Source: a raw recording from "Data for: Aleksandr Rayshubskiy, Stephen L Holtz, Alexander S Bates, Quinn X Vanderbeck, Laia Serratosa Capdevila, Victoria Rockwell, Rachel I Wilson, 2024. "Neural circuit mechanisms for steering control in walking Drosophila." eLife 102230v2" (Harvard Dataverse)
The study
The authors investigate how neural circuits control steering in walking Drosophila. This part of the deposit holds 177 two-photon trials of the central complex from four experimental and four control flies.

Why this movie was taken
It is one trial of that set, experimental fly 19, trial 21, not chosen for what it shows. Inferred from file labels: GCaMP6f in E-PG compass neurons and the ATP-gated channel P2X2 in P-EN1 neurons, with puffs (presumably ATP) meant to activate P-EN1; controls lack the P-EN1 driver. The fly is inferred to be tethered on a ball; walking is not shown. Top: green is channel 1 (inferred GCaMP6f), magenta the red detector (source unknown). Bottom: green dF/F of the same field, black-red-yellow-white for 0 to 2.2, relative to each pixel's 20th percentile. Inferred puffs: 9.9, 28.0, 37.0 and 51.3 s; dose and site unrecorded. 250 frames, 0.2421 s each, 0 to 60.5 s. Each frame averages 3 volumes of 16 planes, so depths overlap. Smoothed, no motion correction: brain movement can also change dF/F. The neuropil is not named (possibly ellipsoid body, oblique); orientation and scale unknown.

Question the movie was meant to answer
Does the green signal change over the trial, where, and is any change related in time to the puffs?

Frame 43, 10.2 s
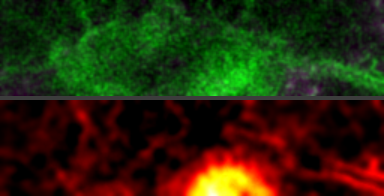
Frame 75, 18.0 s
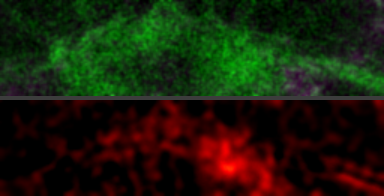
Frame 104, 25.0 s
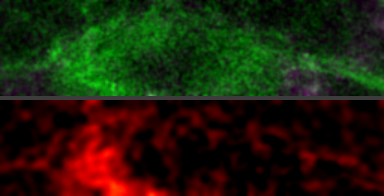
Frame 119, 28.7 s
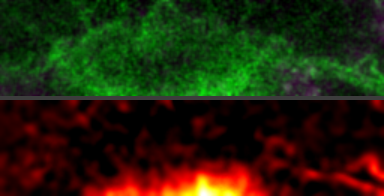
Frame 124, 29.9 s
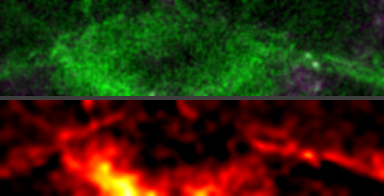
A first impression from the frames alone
Whether the forced bump position lasts may depend on whether the old bump was settled when the puff arrived. Seen: before puffs 2 and 4 the E-PG bump had been held on the far side (about 3 s and almost 8 s). After both, the near-lobe position was lost within 1 to 2 s and activity returned to the far lobe (29.9 and 53.5 s), where it had been before. Before puffs 1 and 3 the bump was already fading or sliding out of the far lobe (9.7 s; 36.0 to 36.9 s). After both, the near side stayed the main site for 4 to 5 s. Known: ring attractors hold a bump by recurrent excitation, and learned visual (ring neuron) input can pull the compass back to an anchored heading. Inference: a settled bump may leave an anchoring bias that restores it after P-EN1 drive, while a bump in transit accepts the new position. Only four puffs, dose and turning are unknown.

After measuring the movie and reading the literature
Fly compass often leaves a forced position quickly
When researchers forced one fly's internal compass to a new position, it first left that position within about two seconds in all five jumps that followed several seconds of steady heading and stayed over seven seconds in the two that did not, but seven events cannot prove a rule, one of the five soon went back, and the paper already reports that such jumps are undone on some trials by a corrective turn.

The claimed rule cannot be established here: the correlation of dwell with persistence is not significant over seven jumps, and walking, dose and other flies could not be tested.

Puffs onto P-EN1 neurons make the fly's compass register a turn it did not make. In this movie 4 of 4 puffs drive E-PG activity to the same lower-right part of the ring within 0.3-0.8 s. The question was whether the forced position lasts longer when the old bump was unsettled.

The immediate description partly holds. Puffs 2 and 4 lose the right lobe after 1.5 and 1.2 s, puff 1 keeps it 7.5 s and puff 3, with lapses, 5.8 s. The grouping is weaker. Before puff 3 the bump had been on the left for 7.0 s, nearly as long as before puff 4 (8.0 s), sliding only in the last second. After puff 4, activity reached the bottom-left for about a second, short of its old angle, and then the right lobe was retaken; over 8 s puffs 3 and 4 have the same right-lobe share, 64%.

Another trial of this fly adds three jumps. Pooled, 5 of 5 jumps from a bump parked at least 3.5 s first lost the forced lobe within 2.2 s, and 2 of 2 without a parked bump kept it over 7 s. These groups were chosen after seeing the data, from one fly.

Could the imaging produce this? Depth and time averaging cannot easily create seconds-long lobe changes, and registration keeps 97-99% of side calls. But the bottom of the ring is cut off and axial movement is uncorrected, so individual returns are uncertain; two coincide with image shifts.

Fly 22 cannot test return. In the control, 7 of 8 puffs leave the peak essentially unchanged; at the eighth, transient right-side activity ends.

The source paper, the nearest I opened, reports jumps to a stereotyped place, compensatory turns, and return in 40% of trials, and analysed only trials with a relatively stable bump because stability was taken to mean goal-directed steering. A parked bump favouring return is what that view predicts, without an anchoring bias in the ring. Evoked strength separates the pairs within this movie but not across both, and spontaneous bump movement is a serious rival.

Seen: the forced jumps and their unequal persistence. Inferred: corrective turning, plus chance. Untested: any mechanism. Left as new is only a possible dependence on dwell, a modest extension of known work.

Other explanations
1. Chance with spontaneous bump movement (about 25%). For: only 7 events; the bump changes side without puffs (main 23.7 s); the source says the bump often moves and that control 'jumps' return 35% of the time, close to 40%. Against: main puff 2 returns within 1.5 s to the old phase.

2. Strength of evoked jump or delivered dose (about 10%). For: in the main movie it separates the pairs perfectly (1.5 s response 1.87 and 1.95 for puffs 1 and 3; 1.15 and 1.06 for 2 and 4). Against: no correlation across seven jumps (peak rho 0.16, integral 0.40). Dose unrecorded.

3. Network anchoring by ring-neuron or recurrent bias, the first reader's proposal (about 7%). For: consistent with plastic-cue attractor work. Against: no cue or walking data; puff 4 neither clearly regained the old angle nor stayed; return by a behavioural turn is already shown in the paper.

4. Projection, averaging, excerpting or movement (<5% for the whole effect). Each frame averages 3 volumes and 16 planes and the field cuts off the bottom of the ring. This cannot easily make seconds-long lobe changes, but it can blur single returns: a bump passing the cut-off bottom can be scored left or right, which matters for puff 4's bottom-left interval and puff 3's lapses. Registration keeps 97-99% of side calls, but axial movement is not corrected; the puff 2 and puff 3 returns coincide with image shifts, which may mean movement artefact or the fly moving.

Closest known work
Nearest opened: PMC12279373 (same deposit). Same: P-EN1 jump to a stereotyped site, return on some trials, restriction to stable pre-puff bumps. What is left as new: only the untested suggestion that pre-puff dwell predicts, event by event, how soon the forced site is lost.

PMC10881393 (opened): virtual +/-90 degree rotations during menotaxis bouts; corrective turns back to the previous heading, with trials of clear return selected. Same goal logic; bar jumps, not P-EN1 drive.

PMC10881397 (opened): 180 degree environment jumps and return to goal; rho as goal-fixation strength; P2X2 in PFL2, not P-EN1.

PMC12321575 (opened): cue informativeness and familiarity change the bump and remapping; related to anchoring, no P-EN1 jumps in the passages read.

Green et al. 2019 (Nat Neurosci): not found in the searchable set and not opened; known only through citations in checks, which credit it with P-EN1-evoked jumps and compensatory turns.

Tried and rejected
Measurements that went against the reading:
- Dwell vs persistence is not significant by any of three measures (p=0.09, 0.31, 0.31).
- Bump speed in the 2 s before the puff: rho 0.41 to 0.45, p>=0.29.
- Puffs 3 and 4 have equal 8 s right-lobe share, 64%.
- Puff 4's left interval is bottom-left, short of the old angle.
- Evoked strength separates the pairs within the main movie, though not across seven jumps.
- Control fly 4: the peak sector is essentially unchanged at 7 of 8 puffs; at 36.0 s it switches from right (307 degrees) to bottom-left (about 30 degrees) as a transient right-side activity, present from about 33 s, ends. So the control is not perfectly clean.

Other:
- Red channel as dose readout: puff 1 rose 15.6 to 16.3 amid a motion burst, others flat; not usable.
- Trial 29's 4.4 s puff gave no jump before the 6.5 s puff and was left out.
- Fly 22 trials 02 and 16: puff-locked lower-right activation, but the pre-puff bump is often not visible, even in raw F over its 5th percentile.
- fly19_trial11: horizontal bands, no ring.

